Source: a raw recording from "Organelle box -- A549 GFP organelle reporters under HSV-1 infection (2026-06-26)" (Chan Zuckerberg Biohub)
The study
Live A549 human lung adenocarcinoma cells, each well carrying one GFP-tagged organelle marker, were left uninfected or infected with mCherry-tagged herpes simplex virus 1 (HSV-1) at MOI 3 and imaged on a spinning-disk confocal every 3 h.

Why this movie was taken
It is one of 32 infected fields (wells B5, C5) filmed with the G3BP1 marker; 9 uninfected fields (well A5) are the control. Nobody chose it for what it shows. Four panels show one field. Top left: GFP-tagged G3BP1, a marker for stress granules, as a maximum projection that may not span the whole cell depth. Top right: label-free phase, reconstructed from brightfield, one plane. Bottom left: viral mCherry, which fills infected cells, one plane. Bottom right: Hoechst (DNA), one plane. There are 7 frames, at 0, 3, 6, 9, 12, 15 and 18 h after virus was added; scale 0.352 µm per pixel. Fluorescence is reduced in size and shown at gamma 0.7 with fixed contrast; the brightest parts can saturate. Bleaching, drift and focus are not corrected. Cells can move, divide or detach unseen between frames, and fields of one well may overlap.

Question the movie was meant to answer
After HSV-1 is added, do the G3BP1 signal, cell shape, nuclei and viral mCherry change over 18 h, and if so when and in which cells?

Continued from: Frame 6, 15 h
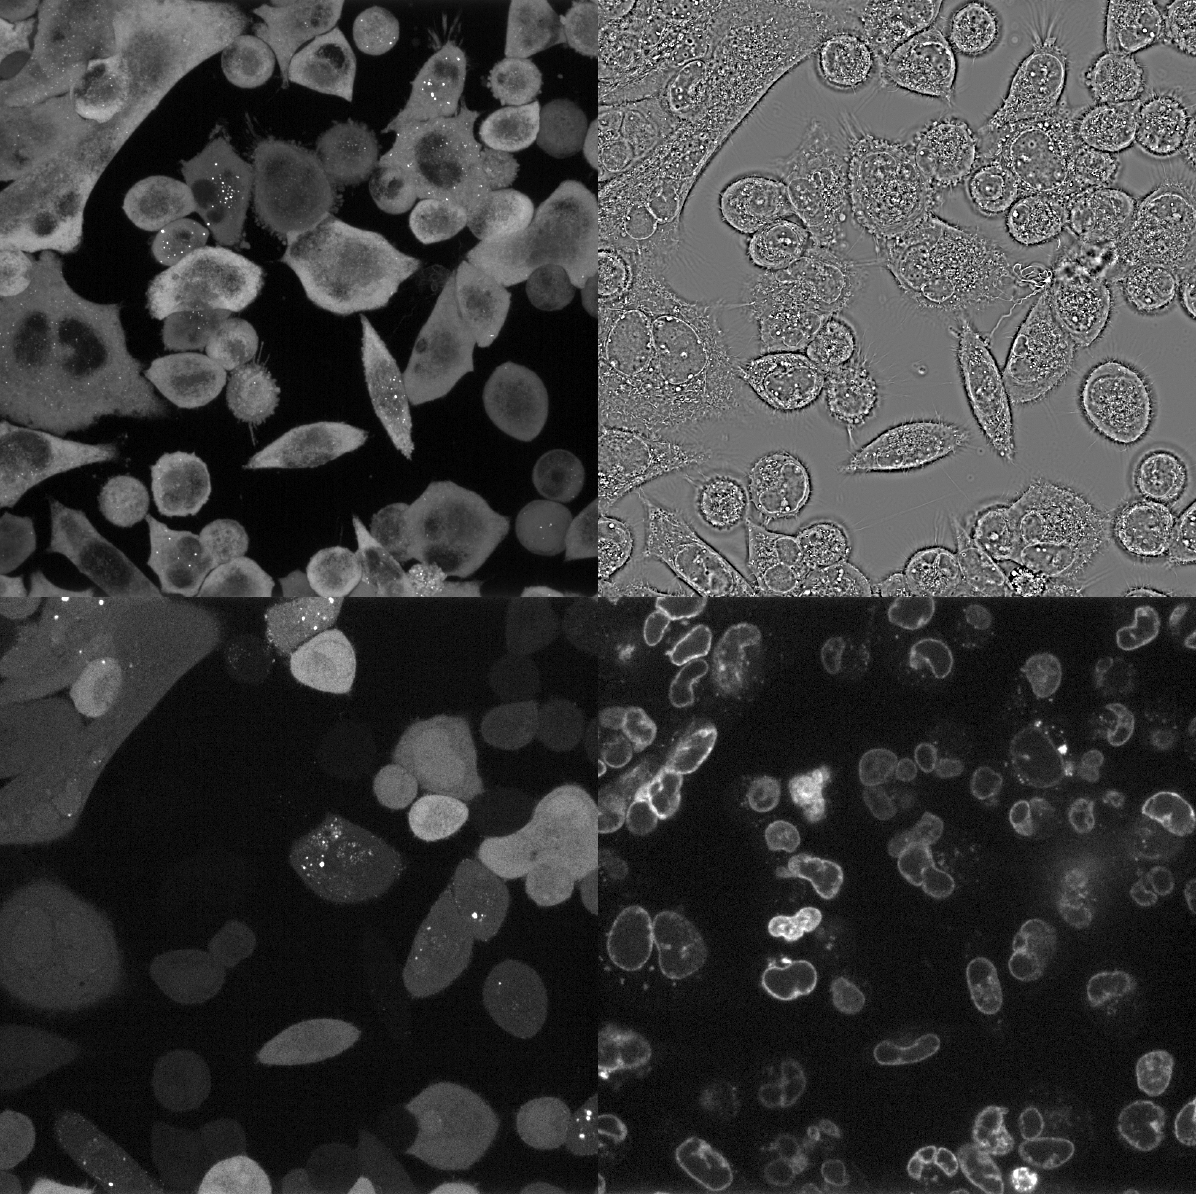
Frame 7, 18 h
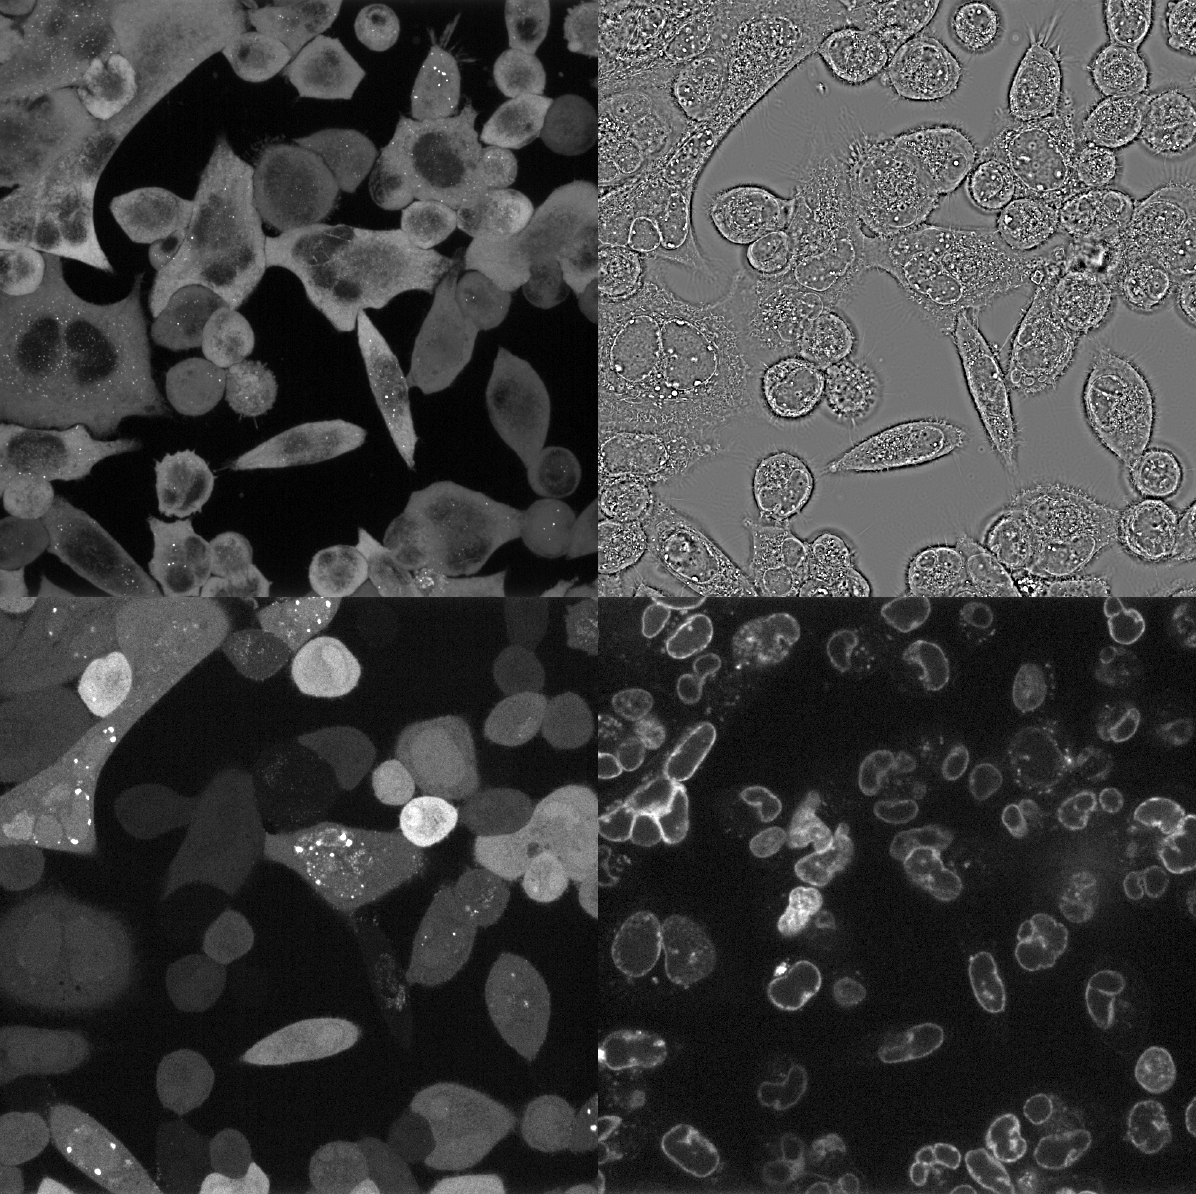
Infected cells are still building viral protein, and cell–cell fusion has become a stronger possibility. Left of centre, a weak expresser with stress granules and its bright neighbour now appear as one multinucleate body with intermediate G3BP1, no internal boundary, and faint mCherry throughout. Mixing of their cytoplasms would explain this, and dilution or viral countermeasures could then have dissolved most foci; close overlap remains possible. HSV-1 glycoproteins can drive such fusion. At the upper left, the curved body with clustered, rimmed nuclei is now about twice as bright in mCherry as the flat cell beside it, with a sharp border between them, so this is not one fully mixed syncytium; the curved body itself may still be one.

mCherry now reaches almost every cell, including faint late positives. The two cells that lost granules by 15 h both gain it, so at least some granule-bearing cells were probably infected but delayed. The central cell's puncta have enlarged without matching G3BP1 foci.

Granules persist in a cell near the top that lacks mCherry and in the thin spindle cell, now clearly though weakly positive. The mCherry-positive binucleate cell and the flat upper-left cell have gained many small G3BP1 foci, so viral expression does not exclude granules. The binucleate cell's nuclei remain intact and Hoechst-rimmed.

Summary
HSV-1 turns an epithelial sheet into separated, virus-expressing cells, while the host's translational stress response appears in only some of them. At 0 h the A549 cells are nearly confluent, G3BP1 is dispersed in the cytosol and no mCherry is detectable. The sheet contracts from 3 h and by 6 h many cells have retracted or rounded, probably as adhesion and cytoskeletal tension change; uninfected fields instead spread and fill their gaps. Viral mCherry appears in about four cells at 6 h, fifteen at 9 h, nearly forty at 12 h, forty-five at 15 h and almost every cell at 18 h, at very different levels. Unequal viral dose, cell state or secondary spread could explain the spread in timing; onset differing by more than 3 h between cells is known for HSV-1 (PMC5671993). Stress granules appear in about nine cells at 6 h and a dozen at 9–12 h, mostly without clear mCherry, fitting translational arrest; some later dissolve. From 6 h in the first positives, and widely by 15–18 h, Hoechst concentrates at nuclear rims, consistent with replication compartments displacing chromatin. By 18 h some cells have probably fused.

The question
Largely answered. Rising mCherry is clear from 6 to 18 h. Cell shape changes at 3–9 h, before most cells show mCherry, so rounding alone does not identify how far a cell's infection has gone. Stress granules form in a minority, clearest from 6 to 12 h and mostly in mCherry-negative cells; the binucleate and flat upper-left cells at 18 h show that the two can coexist. Median G3BP1 signal falls by about a third over 18 h here and in two other infected fields, but stays nearly level in three uninfected ones, so bleaching alone does not explain it; thickening and loss of protein remain unseparated. Rimmed nuclei rise to about half or more of measurable nuclei by 15–18 h in the infected fields, against none in the uninfected ones at those times, although many nuclei were lobed from the start. The uninfected fields also lack mCherry, mass rounding and cells with scattered granules, which ties these changes to virus or inoculum; those fields began sparser, so the match is imperfect.

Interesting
1. Granule-bearing cells mostly lack mCherry at 6–9 h, yet at least two that later lost granules became positive, so some were probably infected but delayed, perhaps by PKR-driven arrest; others may be stressed bystanders. In other work wild-type HSV-1 strains did not accumulate granules, whereas vhs-defective virus did late in infection (PMC4810271). The association is moderately sure, the cause unknown. Staining for ICP4 and phospho-eIF2α, with PKR-knockout cells, would separate these.

2. At 18 h a granule-bearing cell and its neighbour appear to become one body with intermediate G3BP1, and a curved upper-left body gathers rimmed nuclei but keeps a sharp mCherry border with its flat neighbour. Glycoprotein-driven fusion could dilute or dissolve granules. Fusion is likely but unproven, given overlap and 3 h gaps. Mixing two differently labelled cell populations, with faster imaging and gB-blocking antibody, would test it.

3. The central cell accumulates mCherry puncta at 15–18 h without matching G3BP1 foci. They could be lysosomal or autophagic reporter, since mCherry resists acid, or viral assembly sites. The puncta are certain, their identity is not. LAMP1 and capsid staining, plus bafilomycin, would distinguish them.

